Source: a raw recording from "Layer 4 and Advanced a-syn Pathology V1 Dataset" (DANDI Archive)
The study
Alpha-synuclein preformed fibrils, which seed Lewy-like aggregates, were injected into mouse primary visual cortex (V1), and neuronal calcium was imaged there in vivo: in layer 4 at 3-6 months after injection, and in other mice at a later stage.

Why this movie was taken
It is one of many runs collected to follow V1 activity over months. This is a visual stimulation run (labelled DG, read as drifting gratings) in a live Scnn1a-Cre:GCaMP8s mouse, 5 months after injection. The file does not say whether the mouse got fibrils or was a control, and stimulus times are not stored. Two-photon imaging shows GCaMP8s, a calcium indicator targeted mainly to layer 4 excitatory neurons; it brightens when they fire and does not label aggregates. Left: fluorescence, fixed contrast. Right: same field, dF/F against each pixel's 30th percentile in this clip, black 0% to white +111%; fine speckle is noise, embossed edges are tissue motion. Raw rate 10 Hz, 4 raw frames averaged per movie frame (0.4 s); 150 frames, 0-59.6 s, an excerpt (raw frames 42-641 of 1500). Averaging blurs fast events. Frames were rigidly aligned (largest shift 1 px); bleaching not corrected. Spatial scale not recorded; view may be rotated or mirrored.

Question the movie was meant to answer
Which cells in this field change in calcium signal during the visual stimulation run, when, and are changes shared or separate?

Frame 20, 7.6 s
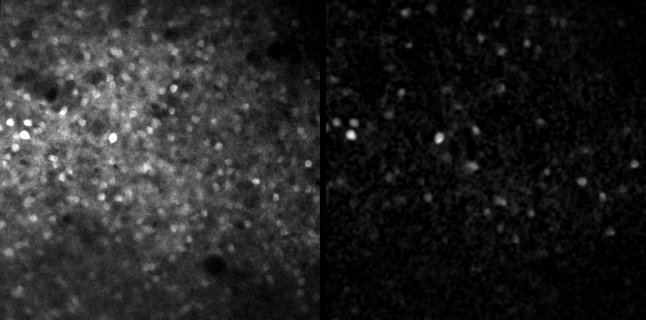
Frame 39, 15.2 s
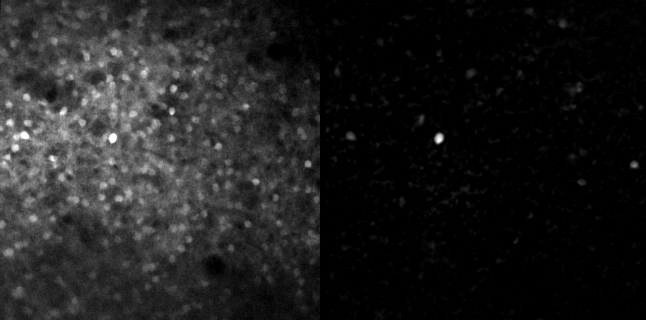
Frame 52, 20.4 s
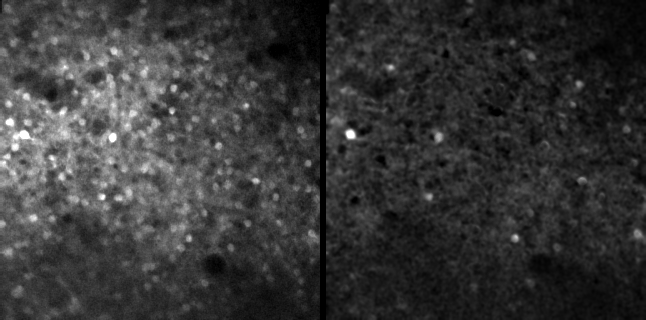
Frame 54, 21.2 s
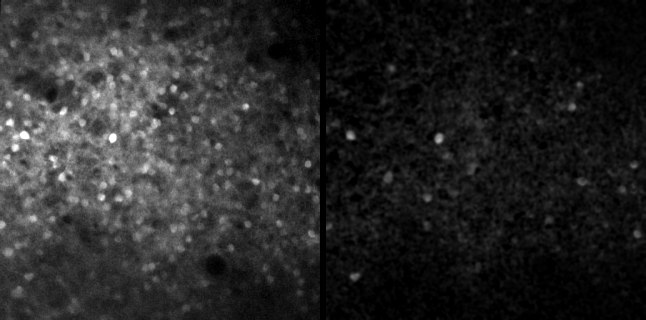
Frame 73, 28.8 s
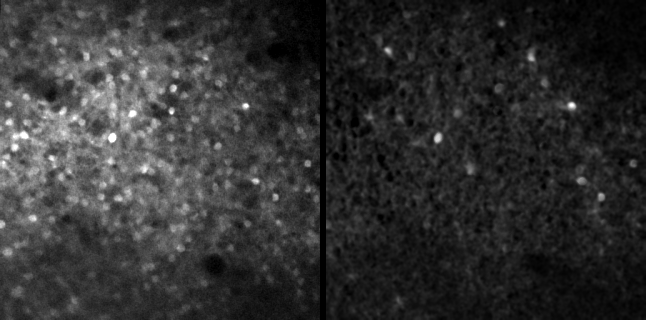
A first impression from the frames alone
A spatially separated group seems to reassemble: a right-side pair is co-active in three epochs, each with the left-of-centre neuron. Seen: the two neighbouring right-side somata are raised together at 7.6 s (weakly), at 27.2-29.2 s and from about 52 s to the end. The left-of-centre neuron, far across the field, is active each time. A soma near the field centre matches in position at 7.6-8.4, 28.8-29.2 and about 47.6 s. The coupling is loose: one member of the pair is active without the other and without the left-of-centre neuron at 0-5 s. Inference: shared tuning, recurrent coupling or a common state could reassemble the group; the near-20 s spacing of the first two or three epochs may reflect the stimulus order. The notes treat these as separate episodes.

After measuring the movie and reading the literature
Neighbouring pair co-active, but no group reassembly shown
Two neighbouring nerve cells in mouse visual cortex brighten together about five times in a minute, but a distant cell is on in only four of these and a central cell in three, so a fixed group that re-forms is not shown.

The claim was that a scattered group of visual cortex neurons re-forms three times: two neighbours on the right, a bright neuron left of centre, and sometimes a cell near the middle. The decisive test, co-activity at fixed grating direction, cannot be run: stimulus times are not stored and only 40% of the run was available.

The pair is real. An objective search finds five co-raised events, near 3, 7.6, 12, 28 and 51-60 s; stricter thresholds leave two to four. Somata are stable in position and the correlation of 0.61 exceeds every shift by whole 4-second cycles (maximum 0.22). It is weaker, and not significant, in the first half alone (0.32, p=0.18).

The group is less secure. The left-of-centre neuron is on in four of five events and largely off in the opening one, and all four cells rise in three of five. That neuron is bright 60% of the clip, without a break from 7.2 to 29.6 s, so its presence between 7 and 29 s tells little. The four-cell score is within chance (p=0.09).

Some results point the other way. The trio of pair plus left-of-centre neuron beats independent shifts before selection (p 0.004-0.01), and from 5 to 44 s the left-of-centre and centre cells each correlate with the brighter pair member (0.65 and 0.70). These cells share slow changes, including a common fall over 30-45 s. Yet 103 triples in this field score as high as this one, against 8.4 in shifted data: shared activity is widespread, and this trio was one among many. The spontaneous run has a similar excess. The wider population does not return to a common pattern, in a test that would see a rise in 10% of cells but not in a handful.

By-product: field brightness cycles every 4.0 s in four of five visual runs and not in the single spontaneous run, by inference the stimulus cadence. A 20-s order is not shown.

Best explanation, inferred: neighbours with partly shared tuning or state, plus a long-plateau neuron. Averaging hides spike order, and a short excerpt can make chance look like recurrence. Treatment is unrecorded, so nothing follows about synuclein; the cells were not securely tracked to other sessions. No source paper was found. Recurring V1 ensembles above shuffled controls are published in layer 2/3 (PMC8376248); nothing general is left as new.

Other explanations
1) Chance chosen by eye, about 12%. For: at least one equal neighbour pair in 46% of surrogates; an equal triple in all 200. LC is on at some time in all three epochs in 32% of shifts, though on >90% of each in only about 1%, uncorrected for selection. Against: R1-R2 cycle-shift maximum 0.22 versus 0.61.
2) A true recurring ensemble or recurrent coupling, about 10%. For: joint LC+R1+R2 activity above shifts and the 5-44 s correlations. Against: all four cells in 3 of 5 events only, four-cell p=0.09, no population recurrence above the test's sensitivity.
3) Common slow state: part of the favoured account. For: the spontaneous run shows similar triples (92 of 12,630 versus 0.06% shifted); LC, R1 and C all fall over 30-45 s. Against: survives population-mean removal; no behaviour data.
4) Processing artefact, about 3%. Alignment: residual shifts <=0.5 px, stable centroids, small neuropil effect; the weak signals at 47-49 s coincide with embossed motion. Averaging to 0.4 s hides spike order and may make separate firing look simultaneous. The 30th-percentile zero hides below-baseline falls in the right panel. Excerpting 40% of the run could by itself create an apparent three-fold recurrence. Saturation limits LC in the left panel.
5) A 20-s stimulus order: not shown. A 4.0-s brightness rhythm is clear in 4 of 5 visual runs including this one, and absent in the one spontaneous run; reading it as stimulus cadence is inference. Detrended population correlation is largest at 20 s but weak (0.10; 0.09 at 28 s), and -0.03 without detrending.

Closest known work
Nearest: PMC8376248 (passages opened). Mouse V1 layer 2/3 ensembles under gratings and in spontaneous activity, above shuffled data and lasting weeks. Same: repeated co-activity of V1 cells. Differs: layer 2/3, long runs, known stimuli, no fibrils, objective detection. Left as new here: only that one layer 4 pair in one clip does this, which is not a new principle.
PMC8643497 (passages opened): striatal fibril seeding raises pairwise correlations in S1 layer 2/3 during whisking, against circularly shifted traces. Differs: area, layer, stimulus; treatment unknown here.
PMC5519560 (passages opened): grating-driven V1 neuropil and distance-dependent cell noise correlations; layer 2/3, no pathology.
PMC10774145 (passages opened): V1 photostimulation activates similarly tuned cells within 30 um; causal, and scale is unknown here.
PMC11015011 (abstract only): grating-related V1 ensembles.

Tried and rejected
Four-cell joint test p=0.09; cells raised in all three named epochs 2 against 3.0 expected. Population recurrence absent, sensitive to about 10% of cells, not to a few. Cross-movie cell tracking mostly at chance, so the non-significant correlations there are not used as refutation. Trial-block correlations (R1-R2 0.56 between, 0.58 within 4-s blocks) cannot separate signal from noise without directions. Withdrawn after a re-check: my first reading that LC-R1 correlation came from one late step and that LC and C were unrelated to the pair; a check shows LC-R1 0.65 and C-R1 0.70 from 5 to 44 s. Part of a check failed and was rerun.

